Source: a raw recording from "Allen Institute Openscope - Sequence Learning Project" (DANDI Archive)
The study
Head-fixed mice on a running wheel passively watch three 2 s natural movie clips (A, B, C) while two-photon microscopy images four visual cortical areas at two depths each. Random-order sessions come before and after training on the fixed sequence A-B-C. The collection was made to study prediction of learned sequences across areas.

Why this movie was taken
One of many recordings, not chosen for what it shows; a random-order session with no earlier training on record. Awake male mouse, 118 days, Cux2-CreERT2;Camk2a-tTA;Ai93(TITL-GCaMP6f); anteromedial visual cortex (AM), 293 µm deep, 3 min into the session. GCaMP6f in upper-layer excitatory neurons brightens when a cell fires. Left: fluorescence, fixed contrast. Right: same field, dF/F against each pixel's median in this clip, 0% black to +31% white; flickering speckle is noise. 142 frames, 0-59.32 s, about 0.42 s apart, each averaging 4 raw frames; motion-corrected, smoothed; 1.2 µm pixels. Running speed 0 throughout. Stimuli change every 2 s. From -1.2 s: A, grey, grey, A, C, A, C, B, C, B, B, grey, C, B, B, grey, A, A, grey, B, grey, B, B, C, B, grey, C, B, A, C, C (last onset 58.9 s).

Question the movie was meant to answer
Before training, which cells, if any, change in fluorescence, when, and is this related to the clips or grey screen?

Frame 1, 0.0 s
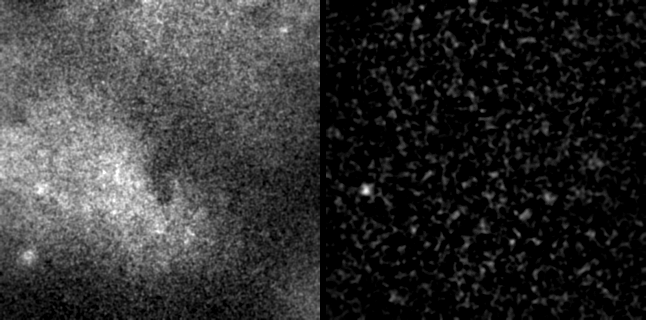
Upper-layer excitatory neurons in AM, a higher visual area, combine visual input from V1 and thalamus with feedback and local recurrent input. When one of them spikes, calcium enters through voltage-gated channels and binds GCaMP6f, which brightens within about a tenth of a second and fades over several tenths of a second or longer after a burst. The experiment asks what these cells do before A-B-C becomes a learned order, so any response here should reflect clip content, grey screen, internal state or spontaneous firing rather than trained prediction. The mouse is stationary, so running is not driving activity.

At this moment the population is mostly quiet, with one exception: a compact, soma-sized spot on the left side of the field stands well above its own median, so this neuron has probably fired recently. Clip A has been on for 1.2 s, which fits a response to A, but one coincidence cannot separate that from spontaneous firing. A second cell, near the lower left, is bright in raw fluorescence yet shows no dF/F increase, suggesting high resting indicator signal rather than a current burst. The diffuse glow is probably mostly neuropil, dendrites and axons, and the dark gaps may be vessels or their shadows; few somata stand out, so weakly active cells could be missed.

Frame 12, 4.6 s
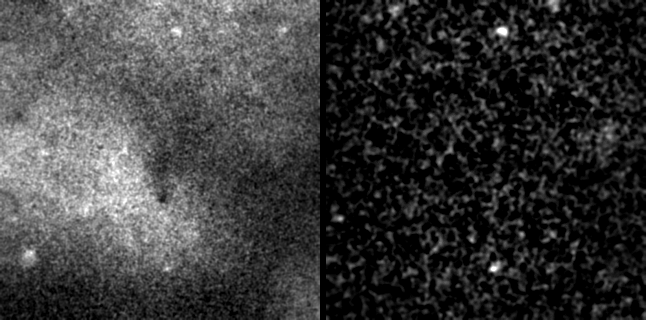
The population falls silent during grey and then, late in grey, a different set of cells becomes active. The left neuron's signal is back near baseline by 0.8 s, as expected if its calcium was pumped out after a brief burst. No soma stands out through 3.8 s, so neither grey onset recruits an obvious response here.

The first to rise is a soma-sized cell at the upper left, at 4.2 s, about 0.6 s before the next A. By 4.6 s it is still raised and two compact, probably somatic spots brighten strongly, one near the top and one near the bottom, while fluorescence rises by about 2% across the field, probably from shared neuropil input. All this begins before A starts at about 4.8 s, so A cannot explain the first of these cells, nor comfortably the other two unless frame averaging reaches past its onset. Spontaneous activity or an arousal change is more likely. The tissue stays in register and about equally sharp, which argues against a focal shift. The steadily bright lower-left cell still shows no burst.

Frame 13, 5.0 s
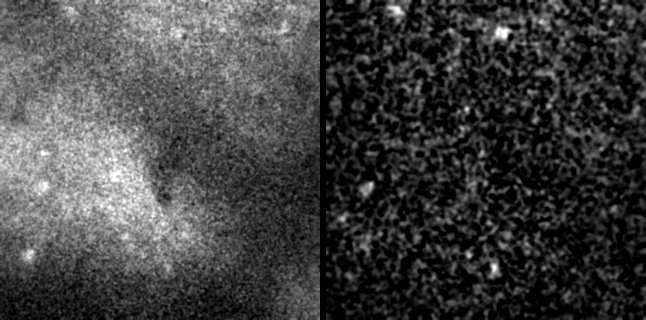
AM adds active neurons just as clip A begins, during the strongest field-wide rise so far: fluorescence is up by about 4% everywhere, twice the level at 4.6 s. A rise shared across the field suggests common neuropil input, such as a network-wide or arousal fluctuation; it began before A, so A alone does not explain it. Above it, a soma-sized cell on the left brightens from near its baseline, and the upper-left cell grows stronger. A started about 0.2 s earlier. Visual activity spreads through mouse cortex within about a tenth of a second [PMC8865670], so the left cell's rise is compatible with an onset response. It lies at the same place as the neuron that was bright during the previous A, so the same cell has now been active in two A clips, a first hint of repeatable drive by A.

The upper-left cell began before A, and the top and bottom cells stay raised but look slightly weaker, as expected while calcium clears after firing late in grey. Activity spanning the grey-to-A boundary therefore still favors some spontaneous or arousal-linked firing. Tissue position and sharpness do not change, so focal movement is an unlikely cause.

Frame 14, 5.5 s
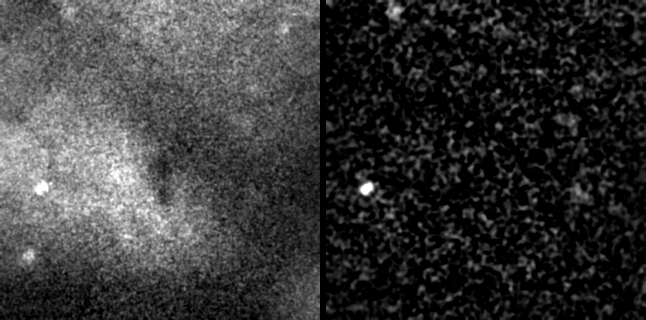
The left cell keeps firing into clip A while the cells that were active during late grey fall silent, so activity has passed from one small group to a single dominant neuron. Its soma now saturates the dF/F range and stands out clearly in raw fluorescence. Calcium that still climbs about 0.7 s after A began means spikes are arriving faster than the cell can clear it, more like sustained or repeated drive than one onset spike. That strengthens the case for a response to A, though a spontaneous burst remains possible until A repeats.

The top and bottom cells drop to near baseline within one frame step, and the upper-left cell dims. Firing there probably stopped around A's onset, in keeping with brief spontaneous bursts; suppression by A is only a guess. The steadily bright lower-left cell hardly changes, which argues against a large focal shift as the cause. Faint, broad patches toward the right are too close to noise to call responses.

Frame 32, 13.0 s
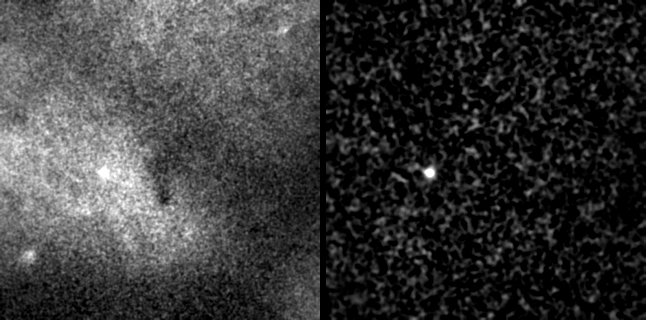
The left neuron fires through most of clip A but stays silent when A returns, and activity then passes to a different cell. Its calcium is high from 5.5 to 6.3 s, falling by 6.7 s and near baseline by 7.6 s, early in C. A single brief burst should have faded sooner, so it probably kept adding spikes for about a second. It shows no clear rise at any time in the A from 8.8 to 10.8 s. It has therefore been active in two of three A clips and in nothing else: A tuning remains possible, but it is not reliable, and spontaneous firing fits too.

Late in the active A, two other small spots, one near the top and one below the gap, brighten briefly at 6.3 s. Thin branching processes at the lower right corner light at 6.7 s and fade by 7.6 s, probably active dendrites or axons. A small spot at the upper right flickers at 8.0 s during C.

By 13.0 s a previously quiet neuron beside the dark gap fires strongly, saturating dF/F. B began only 0.2 s earlier, and the cell is already visible at 12.6 s, so firing probably started at the end of C unless that frame's averaging reached past B's onset. Overall, activity remains sparse.

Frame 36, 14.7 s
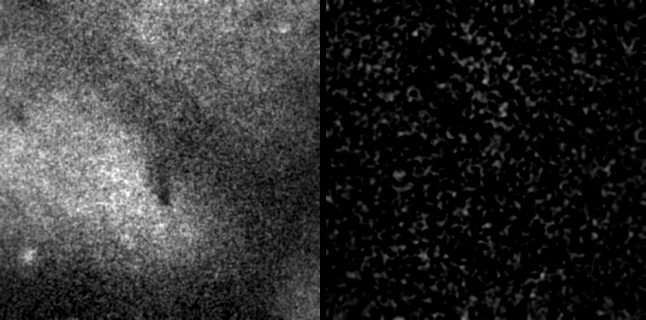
The neuron beside the dark gap stops firing and clears its calcium while B is still playing: its dF/F falls from saturation at 13.0 s to a smaller spot at 13.5 s, a faint one at 13.9 s, and near baseline by 14.3 s. That decline over about a second fits a single brief burst around the C-to-B change, followed by calcium extrusion and release from GCaMP6f, rather than drive throughout the clip.

A second neuron, below and to its left, then fires about 1.5 s into B. It is barely above the speckle at 13.9 s, clear at 14.3 s and gone by 14.7 s, so this was a brief burst. It might prefer a later part of B, or be spontaneously active; repeats of B are needed to tell. A few neighbouring spots rise a little above the speckle at 13.5 and 13.9 s, perhaps a few spikes in nearby cells, but each lasts only one frame.

By 14.7 s, just before C, no soma stands out, and fluorescence is about 1% lower across the field, probably quieter neuropil.

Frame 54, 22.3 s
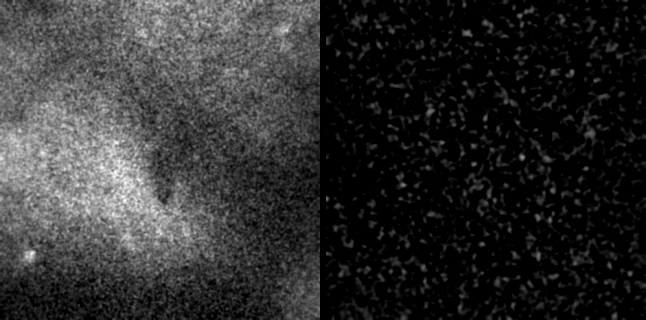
AM stays sparsely active through C, two B presentations and the return to grey, with two clear somata. At 15.1 s, 0.3 s into C, a neuron just below the gap brightens sharply in both signals and is gone by 15.6 s, as after a short burst. A response to C's onset is possible, but one event cannot show it.

A left-side neuron, about 30 µm from the one active in A, then fires in two bouts. It is faintly raised late in C, at 16.4 s, peaks at 16.8 s just as B begins, dims by 17.7 s, then brightens again at 18.1 and 18.5 s and is at baseline by 19.8 s. The first bout started before B could drive it; the second falls 1.3 to 1.7 s into B and could be a late-B response, but it does not recur in the B that follows.

The gap-side neuron stays silent through both B clips, so its earlier burst was not reliable B tuning. Its lower-left neighbour is at most faintly raised at 18.5 s, 1.7 s into B.

At 19.8 s fluorescence rises about 1% across the field, probably shared neuropil activity, with two weak one-frame spots on the left and upper left. This has subsided by 20.2 s, and no soma is active after grey begins.

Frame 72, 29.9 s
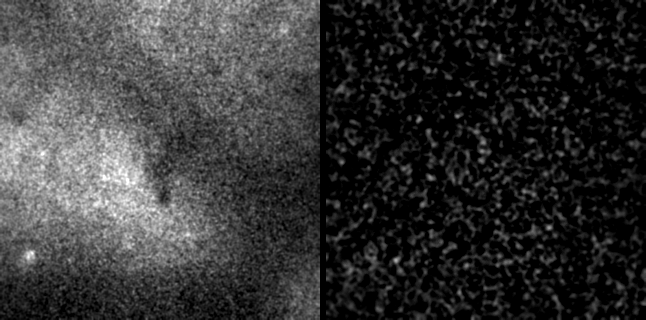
AM stays sparse through C, two B presentations and the return to grey, but three left-side neurons each give a short burst. At 24.0 s, 1.2 s into C, a soma toward the upper part of the left group brightens by about a quarter, with a clear raw match, and is gone 0.4 s later. At 26.5 s, 1.7 s into the first B, the neuron that fired in bouts around 16.8 and 18.5 s brightens again for one frame. Its 18.5 s bout also fell about 1.7 s into a B clip, a slight hint of late-B drive, though it was silent in the B clips that immediately followed each of these.

At 27.3 s, 0.5 s into the repeated B, a compact soma between the left neuron and the steadily bright cell fires; it is faint at 26.5 s, before this B began, and gone by 28.2 s. One event cannot show a response to B.

The gap-side neuron is silent through both B clips and its lower-left neighbour shows no clear burst, weakening their links to B. At 23.1 and 23.6 s, early in C, a faint patch at the upper left may be a dim cell or dendrite. No soma stands out 1.1 s into grey.

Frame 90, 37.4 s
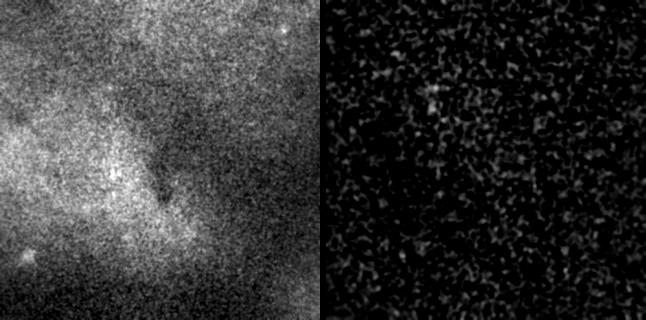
Several neurons fire in turn from late grey through two consecutive A clips. At 30.3 and then 30.7 s, late in grey, two different cells left of and below the gap brighten briefly, before A can drive them. During the first A, the left neuron that was active at 0.0 s and in the A from 4.8 s fires again: it rises at 31.6 s, 0.8 s into the clip, is bright at 32.0 s and at baseline by 32.4 s. It has now been active in three A clips and in no other stimulus, which strengthens possible A tuning, although it was silent in the A at 8.8 s and stays silent in the repeat that follows.

In that second A a different neuron takes over, next to the cell that fired at 14.3 s. It is at baseline at 32.4 s and saturates dF/F from 32.8 to 33.7 s, dims at 34.1 s and is near baseline by 34.9 s. That plateau of about a second suggests repeated spikes. It appears right at A's onset, within the time averaging of one frame, so an onset response and a spontaneous burst that happened to start then cannot be separated.

At 37.4 s, 0.6 s into B, a weak two-part patch brightens at the upper left. Its lower part is where a faint patch lit at 23.1 s, so it may be a dim cell or dendrite. The gap-side neuron stays silent, and this grey recruits no clear soma.

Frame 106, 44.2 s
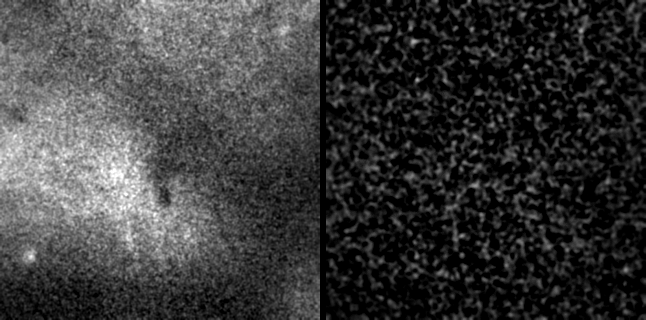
AM stays mostly quiet through the end of B, grey and two further B clips, with one clear event. At 38.3 s, about 1.5 s into the first B, the lower-left neighbour of the gap-side neuron fires, with a raw match; it is weaker at 38.7 s and gone by 39.1 s, as after a short burst. This is the cell that fired at 14.3 s, also about 1.5 s into B. Two bursts at the same late phase of B make it a candidate for a response to late-B content, but it stays silent in the next two B clips, so any such drive is unreliable. The weak upper-left patch from 37.4 s fades over about a second.

No soma stands out in the grey or in either later B.

From 43.4 to 44.2 s fluorescence climbs by 1 to 2% across the whole field with no soma standing out. The tissue neither shifts nor blurs, so shared neuropil activity is the likeliest source.

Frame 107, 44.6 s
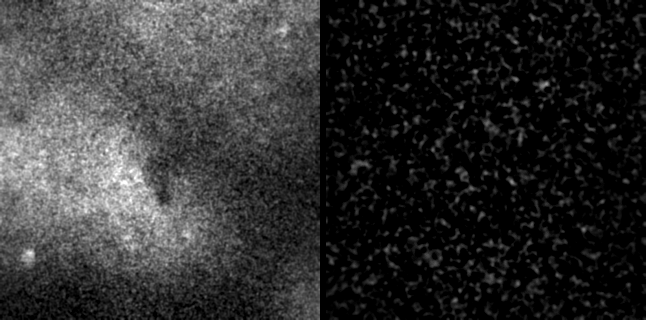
AM stays quiet through late B, and the field-wide rise that peaked at 44.2 s is already gone 0.4 s later, about 1.8 s into the clip. It built up over about a second, covered the whole field evenly and ended within one frame step, dropping by nearly 3%. Shared neuropil input that stopped could fade this fast, because GCaMP6f releases calcium within a few tenths of a second after weak activity. The tissue stays in register and equally sharp across the drop, which argues against a focal shift, and no single process stands out enough to count as a dendrite firing.

No soma clearly fires. A weak patch toward the upper right and another near the left edge barely exceed the speckle. The gap-side cell and its lower-left neighbour stay silent throughout this B, including at 1.5 s, when the neighbour has fired in two earlier B clips. Late-B drive of that cell is therefore unreliable at best.

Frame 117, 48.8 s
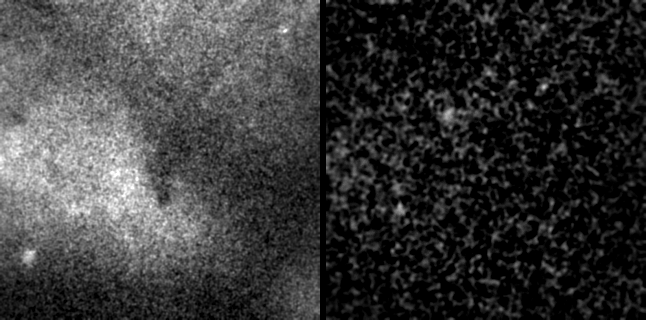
A small left-side group becomes active around the C-to-B change, and one of its cells then fires again late in B. A neuron cut off by the left edge is faintly raised at 46.3 s, saturates dF/F at 46.7 s, about 0.2 s before B, and is gone by 48.0 s, as a short burst would be once its calcium clears. Two weak patches beside it vanish too. The timing favours late-C or spontaneous firing over B drive.

The lower-left neighbour of the gap-side neuron rises with it, also before B, and is clear at 47.1 s. It then dims and flares again, saturating at 48.4 s, 1.5 s into B, with a dimmer cell just above it, before fading at 48.8 s. The persistence needs at least two bouts of spikes. This is the third burst of this cell at about 1.5 s into a B clip, after 14.3 and 38.3 s, so a late part of B may help drive it. However, here it was already active before B, and it was silent or at most weak in the other B clips so far.

At 48.8 s, as grey begins, a new soma-sized patch brightens toward the upper left amid a slight field-wide rise. B's end, spontaneous firing or a response to grey's onset are possible; it needs to persist.

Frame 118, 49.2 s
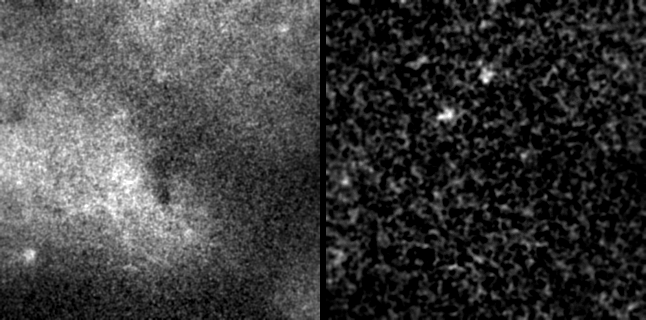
Two neurons toward the upper left become active as B gives way to grey, and the patch first seen at 48.8 s now holds up as real firing. Its dF/F sharpens into a bright two-lobed spot 0.3 s into grey, with a faint match in raw fluorescence, so calcium is still entering faster than it is cleared. A second compact, probably somatic spot above and to its right rises from barely above the speckle and also shows faintly in raw fluorescence. The whole field rises too, by up to about 3%, so shared input may be present, but both cells stand about a fifth above their own surroundings, which points to local spiking.

Loss of B or a response to grey's onset could drive them, but the first was already rising at the switch, and neither cell was active in any earlier grey period. Spontaneous co-firing remains as likely.

The small spot above and right of the steadily bright cell, which saturated late in B, is gone, so its firing stopped near B's end. Weak patches at the left edge and top are unconvincing.

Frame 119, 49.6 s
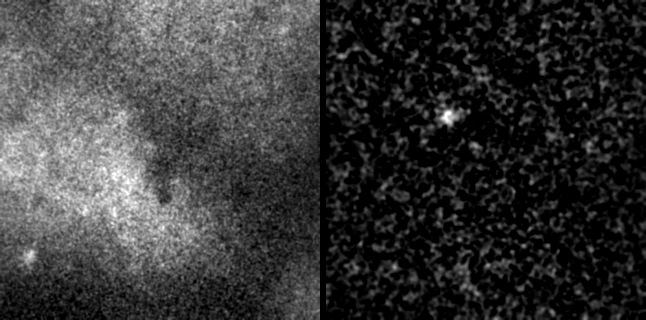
The two upper-left neurons part ways 0.8 s into grey: the lower one keeps firing while its partner falls silent. The lower cell's dF/F spot stays bright at the same place and fills out from two lobes into a rounder, soma-sized patch. GCaMP6f signal from a single brief burst should be fading by now, so this cell has probably added spikes since 49.2 s. The cell above and to its right drops almost into the speckle within one frame step, and its faint raw match disappears, which fits only a few spikes followed by quick clearance.

Their different time courses weaken the idea of one shared drive at grey's onset, although transient and sustained responses to the same change remain possible. The lower cell began at the switch and no other soma joins it, so spontaneous firing is still at least as likely. The left-edge and top patches do not persist, and a thin arc at the upper left is too weak to call an active process.

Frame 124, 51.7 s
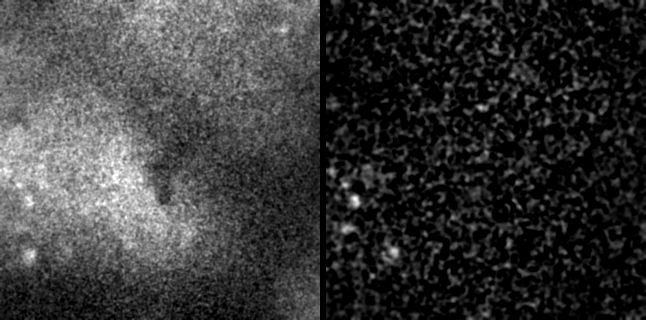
AM hands activity from the upper-left neuron to a left-side group as grey gives way to C at about 50.9 s. The upper-left cell adds spikes through most of grey: its calcium keeps climbing to a peak at 50.5 s, falls sharply to a faint patch by 50.9 s and is gone by 51.7 s. That run closely matches this grey period, but the cell was silent in all six earlier ones, so slow spontaneous firing remains plausible. A neuron at the top edge joins late in grey, at 50.5 s, before C could drive it, stays bright at 50.9 s and is quiet by 51.3 s.

About 0.4 s into C, a left-side neuron saturates dF/F from baseline and stands out in raw fluorescence, then dims by 51.7 s, as after a short burst. It is the neuron that fired once at 27.3 s, then during B. Three weaker spots appear around it at 51.7 s, including one to the right of the steadily bright cell; these somata or processes need to persist. Shared drive from C's onset is possible, but the bright neuron was silent in every earlier C, which favours a spontaneous bout.

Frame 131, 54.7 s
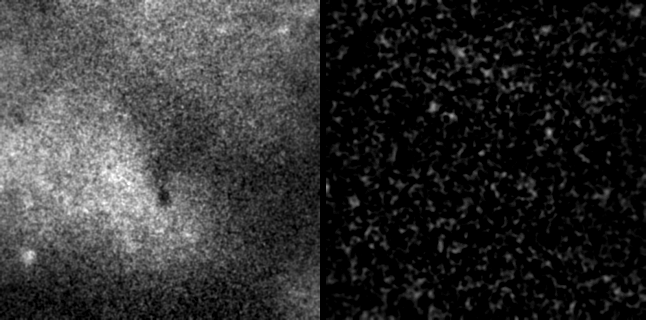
One left-side neuron fires again around the C-to-B change, and this time keeps firing. It is the cell left bright at 51.7 s: its signal falls into the speckle by 52.2 s, is faintly back at 52.6 s, and saturates dF/F at 53.0 s, about 0.1 s into B, with a raw match. It stays strong to 53.9 s, weakens at 54.3 s and is nearly gone by 54.7 s. A single brief burst should clear sooner, so it probably added spikes through much of B. The same cell fired once early in the B at 26.8 s, so B could have boosted it. However, the hint before B's onset, its activity in the preceding C and its silence in most other Bs favour bouts of spontaneous firing.

Its three weaker neighbours fade to traces at 52.2 s, so they fired only briefly. Meanwhile, processes in the lower right corner brighten at 52.2 s, in mid-C, fade by 53.0 s and return weakly at 53.4 and 53.9 s, during B. Similar ones lit late in A, so they are not tied to one clip. Weak spots at 54.7 s need to persist, though one lies where dim patches lit at 23.1 and 37.4 s and so may be a weakly active cell.

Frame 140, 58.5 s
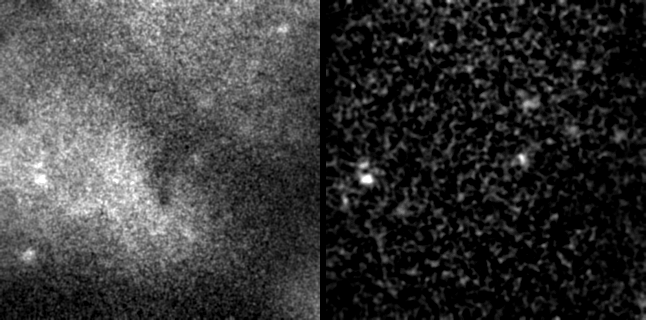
AM falls nearly quiet through clip A and early C, then several neurons fire late in C. In A, only a small upper-left spot flickers, at 55.1 s. The left neuron that fired in three earlier A clips gives no clear rise, so it has now missed three of six, which weakens A tuning without excluding it. The weak spots at 54.7 s did not persist.

From 57.6 s, 0.7 s into C, the lower-right processes brighten again, stay bright at 58.1 s and fade by 58.5 s. They were also active in the previous C, but earlier late in A, so a preference for C is only a possibility. At 58.1 s a small soma or process near the left edge brightens for one frame.

By 58.5 s a left-side neuron, about 13 µm from the one active in A and quiet or at most faint until now, saturates dF/F and shines in raw fluorescence, with a weaker lobe above it where the 18.5 s cell lies. On the far side of the gap from the 13.0 s cell, another neuron fires for the first time, and a dimmer one brightens above it. Local raw matches favour real spiking despite a slight field-wide rise. All precede the next C, so late-C content or spontaneous co-firing could drive them.

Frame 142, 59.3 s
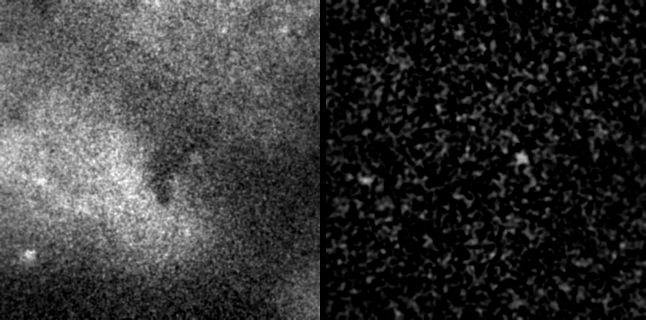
The neurons that fired late in C go quiet at different rates as C repeats at 58.9 s, and no new soma clearly joins them. The left neuron's dF/F falls from saturation to a small spot by 58.9 s and a faint trace by 59.3 s, with its raw signal dimming too, as calcium clears after a burst. Its upper lobe and the dim cell above the gap-side neuron are gone by 58.9 s. The neuron on the far side of the gap stays bright at 58.9 s and is only somewhat weaker at 59.3 s, so it probably added spikes. It began before the repeat, so the new onset need not drive it.

This neuron was silent late in the earlier C clips, so its one burst gives no evidence of late-C drive. Over this minute most firing shows no reliable link to any clip or to grey. The exceptions are only candidates: the left neuron active in three of six A clips and nothing else, and the cell that fired about 1.5 s into three of ten B clips. Few repeats leave weak tuning open.

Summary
Upper-layer excitatory neurons in AM combine visual input, feedback and local recurrent input. Spiking admits calcium, which brightens GCaMP6f. Over this minute in a stationary mouse, activity stayed sparse and passed between single cells and small groups. One left neuron fired at 0.0, 5.0-6.7 and 31.6-32.0 s, each time during A. Its left-side neighbours fired at other times: around 16.8, 18.5 and 26.5 s; at 24.0 s; at 27.3 and 51.3-54.3 s; and at 32.8-33.7 s. A cell left of the dark gap fired at 12.6-13.9 s, around B's onset, and its lower-left neighbour at 14.3, 38.3 and 46.7-48.8 s. An upper-left neuron fired from 48.8 to 50.5 s through most of a grey period, and several cells fired together at 4.6-5.0 and 58.5 s. Most signals cleared within about a second, as after brief bursts; some persisted for one to two seconds, probably from added spikes. The tissue stayed in register and in focus, so these changes are not movement.

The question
The movie answers this partly. It shows that a couple of dozen small sources change before training, and when. It does not establish why. The best candidate for a clip response is the left neuron: it was active in three of six A clips and in none of the other presentations. Chance seldom produces that (about 1% across all active sites, but about 8% if the first, partly recorded A is left out). A second candidate fired about 1.5 s into three of ten B clips, but it began before one of them and that phase was noticed afterwards. The cell that fired around B's onset at 13.0 s did not fire again in B, and the upper-left cell fired in only one of seven grey periods. Mean fluorescence did not differ clearly between clips and grey. Spontaneous firing or variable visual drive fits most events. In this type of mouse, population imaging misses most isolated spikes [PMC8060029], so quiet cells need not be silent and weak tuning could be missed.

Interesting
First, processes in the lower right corner brightened together late in an A clip (6.7 s), in mid-C (52.2 s), weakly in the following B (53.4 s) and in C again (57.6-58.1 s). They could belong to one neuron whose soma lies outside the plane, or to several axons sharing input. Confidence that they recur is high, low about their identity. Volumetric imaging or sparse labelling could trace them.

Second, at least six distinct left-side cells, some only 10 to 20 µm apart, took turns firing and only sometimes fired together (48.4, 51.7, 58.5 s). This could reflect a locally connected ensemble or simply more labelled cells there. Confidence that the cells are distinct is good, low about any ensemble. Pairwise correlations over the full session, tested against shuffled timing and corrected for neuropil, would help.

Third, fluorescence rose by 2 to 4% across the whole field for about a second at times, most at 5.0 s, and several cells fired during that rise. Shared input or an arousal change could explain this. Pupil size and simultaneous recordings from the other planes could test it.

